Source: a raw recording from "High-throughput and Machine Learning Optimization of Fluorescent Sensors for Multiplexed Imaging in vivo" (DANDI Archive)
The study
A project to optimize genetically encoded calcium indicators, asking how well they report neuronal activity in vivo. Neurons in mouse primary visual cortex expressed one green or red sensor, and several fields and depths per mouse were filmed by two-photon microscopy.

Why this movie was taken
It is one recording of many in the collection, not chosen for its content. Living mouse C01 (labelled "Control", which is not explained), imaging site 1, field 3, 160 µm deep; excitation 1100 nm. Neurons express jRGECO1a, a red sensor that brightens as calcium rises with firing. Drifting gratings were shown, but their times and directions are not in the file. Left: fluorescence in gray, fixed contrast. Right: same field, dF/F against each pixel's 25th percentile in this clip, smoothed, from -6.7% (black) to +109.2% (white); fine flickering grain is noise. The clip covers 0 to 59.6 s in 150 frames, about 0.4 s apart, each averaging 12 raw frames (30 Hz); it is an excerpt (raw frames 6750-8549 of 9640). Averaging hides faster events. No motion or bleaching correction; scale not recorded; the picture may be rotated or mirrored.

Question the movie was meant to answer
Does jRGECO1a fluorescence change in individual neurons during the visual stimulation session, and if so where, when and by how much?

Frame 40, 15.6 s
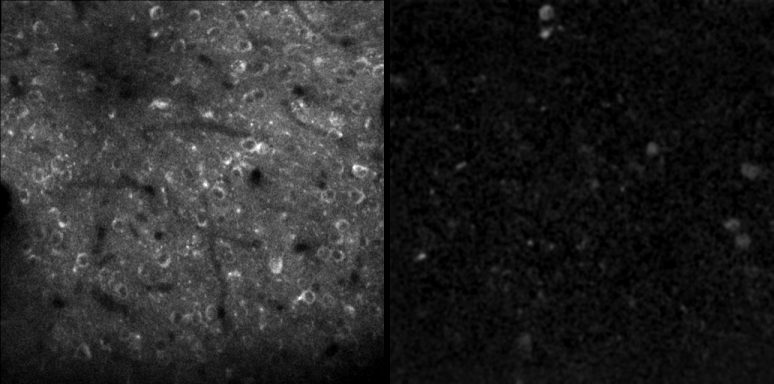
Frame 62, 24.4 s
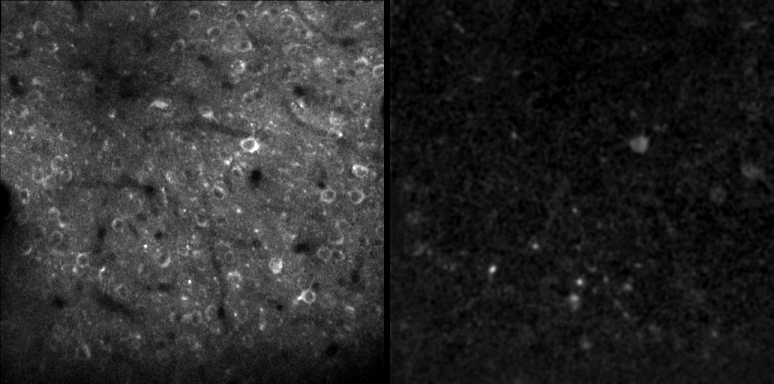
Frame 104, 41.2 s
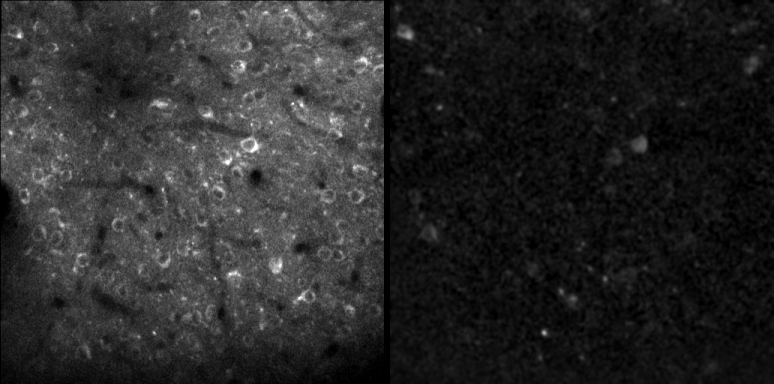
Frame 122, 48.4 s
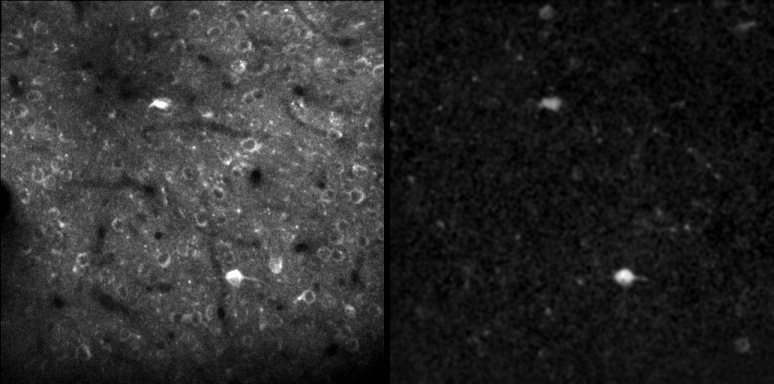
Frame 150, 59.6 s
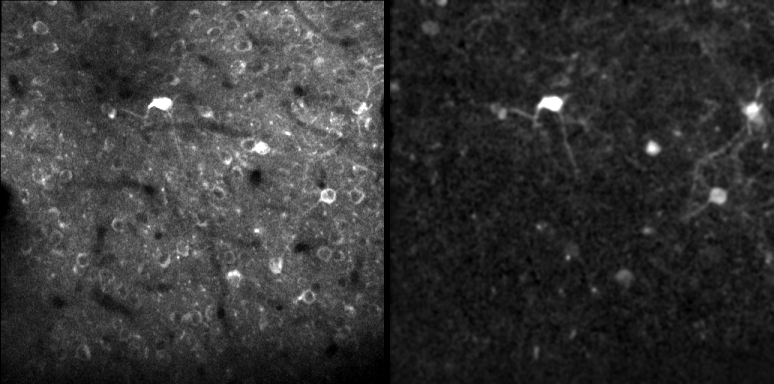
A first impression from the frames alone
One neuron switches from about 30 s of silence to repeated, lengthening bursts, after a weak build-up. Seen: the kymograph through this soma shows modest events near 4.4 and 6.4 s and almost nothing from about 13 to 42 s. A faint elevation then appears by about 42-45 s, followed by display-ceiling bursts from 46.4, 51.2-51.6 and 57.2-57.6 s, with a smaller rebound near 49 s. The second burst stays at the ceiling longer than the first, and the third is still there when the clip ends. Known: L2/3 cells in V1 are tuned and depend on arousal. Inference: the build-up and unequal spacing, roughly 5-6 s rather than 8 s, suggest a lasting change in this cell's excitability or in brain state, not simple locking to the stimulus. Slow burst firing in an over-expressing or unhealthy cell is an alternative, as is slow axial drift.

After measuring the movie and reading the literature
Quiet visual-cortex neuron resumes strong activity late in clip
One bright neuron in mouse visual cortex was nearly silent for about 30 seconds and then brightened strongly three times, but similar quiet gaps occur in other cells, and a one-minute clip without stimulus or behaviour records cannot show whether the cell itself changed.

No stimulus log, running or pupil trace exists here, so the cause of this cell's pattern cannot be tested; the pattern itself can.

Seen: one bright neuron fires early (rises at 4.4 and 6.4 s, to +52%), is nearly silent from 13 to 41 s (mean +0.3%, SD 2.5%), steps up slightly at 42.0 and 44.4 s, then rises strongly at 46.4, 51.6 and 57.6 s, with a smaller rise at 48.8 s. Its dendrites brighten with it. The soma saturates, but an unsaturated rim and the dendrites also show larger, longer late events. Drift is at most 0.1 px and no focus step appears, although that test is weak. Since the cell was active at the start, it resumes activity; it does not switch on for the first time.

How unusual is it? A gap of at least 30 s followed by at least three events occurs in 9 of 49 active cells here, and in 7 of 170 and 3 of 126 in two sister fields. This cell was noticed as the most extreme of 252 in late-minus-early activity. Averaging cannot make a 30 s gap, but a 60 s excerpt can make ordinary activity look like a switch.

Does the stimulus explain it? Field brightness follows an 8 s cycle in 4 of 6 movies, and the recording length fits a published session of forty 8 s trials. On that schedule the clip is shorter than a full set of eight directions, so absence of repetition says little. Yet the target is not significantly locked to the inferred gratings (63% of its rise, p = 0.16; population 60%), and the onsets at 42.0, 48.8, 56.8 and 57.6 s fall in inferred blanks. A rotating direction order, which could turn silence and build-up into one pass across a preferred range, has mixed support: recurrence after four trials in 5 of 6 movies, weaker after neuropil subtraction, and no likeness of neighbouring trials.

Does brain state explain it? The cell correlates weakly with 240 distant ROIs (r = 0.26, p = 0.007) and with a second bright cell (r = 0.58, p = 0.013, chosen afterwards), but the population shows no step at 42.0 or 46.4 s. Shared stimulus drive could give the same correlation.

Its decay constants, 1.9-3.2 s, exceed the published 0.39 s half-decay, so indicator loading or continued firing probably smooths its bursts.

I judge it most likely ordinary, uneven V1 firing (about 0.55), with shared state next (0.2). A lasting change in the cell's excitability is neither shown nor excluded (about 0.1). The nearest opened paper, PMC4846379, has the same indicator, area and apparent schedule but averages over trials. What is left as new is one cell's unexplained time course.

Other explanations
1. Shared brain state (arousal, running), about 0.2 (inference). For: target correlates weakly with 240 ROIs more than 50 px away (r = 0.26, circular-shift p = 0.007) and with the second bright filled cell (r = 0.58, p = 0.013; that cell was picked after the fact); that cell ranks second of 252 in late-minus-early; V1 interneurons rise with locomotion (PMC5030095). Against: the distant population shows no step at 42.0 s (half of all split points are as large) or at 46.4 s (27% as large). Shared grating drive could also give the correlation. Behaviour is not recorded.
2. Lasting change in the cell's own excitability, about 0.1. For: the target's step at 46.4 s is in the top 1% of split points in its own trace, chosen after seeing it; several onsets in inferred blanks. Against: active at 0-8 s too; three late bursts; the single most extreme of 252 ROIs.
3. Indicator loading or ill health as main cause, about 0.1. For: third brightest of 252 ROIs at rest; decay constants 1.9-3.2 s (saturation and continued firing may stretch them), against published half-decay 0.39 s. Against: the baseline recovers, dendrites look continuous, and that paper saw no nuclear filling with jRGECO1a. Explains slow decay, not timing.
4. Motion, focus, bleaching or saturation, below 0.05. Lateral motion at most 0.1 px; no focus step, by a weak test.

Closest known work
Nearest: PMC4846379 (opened, passages and Methods). Same: jRGECO1a in L2/3 mouse V1, tuned responses, and apparently the same schedule (4 s blank, 4 s grating, eight directions, five repeats, 320 s). Differs: anesthetized mice, trial-averaged, half-decay 0.39 s; the passages read do not describe a single cell going silent and returning. Left as new: only this one cell's unexplained time course.
PMC6181368 (opened, passages): Thy1-jRGECO1a mice, eight-direction gratings, tuned cells; transgenic and trial-based.
PMC5030095 (opened, passages): V1 interneuron activity changes with locomotion and visual context; here cell type and behaviour are unknown.
PMC8397750 (abstract only): trial-to-trial variability and sparse episodic V1 activity, over weeks and with natural movies.
PMC4534383 (abstract only): shared gain and offset variability in visual cortex.

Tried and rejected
- Lateral motion and focus change at 42-46 s: none found; focus test weak.
- Ceiling time as burst length: replaced by unsaturated rim and dendrites.
- Neuropil-corrected gap detector: missed the target, so its counts are discarded; the rerun recovers it.
- Grating locking of the target: not shown, p = 0.16.
- Rotating direction order: lag 4 for it, lag 1 against, weaker after neuropil subtraction.
- 8 s cycle in the two sister jRGECO1a movies: not the best period (10.25 and 10.5 s; power at 8 s 0.12 and 0.02); phase of maximum varies 4.6-7.1 s across movies.
- Population step at 42.0 or 46.4 s: none.

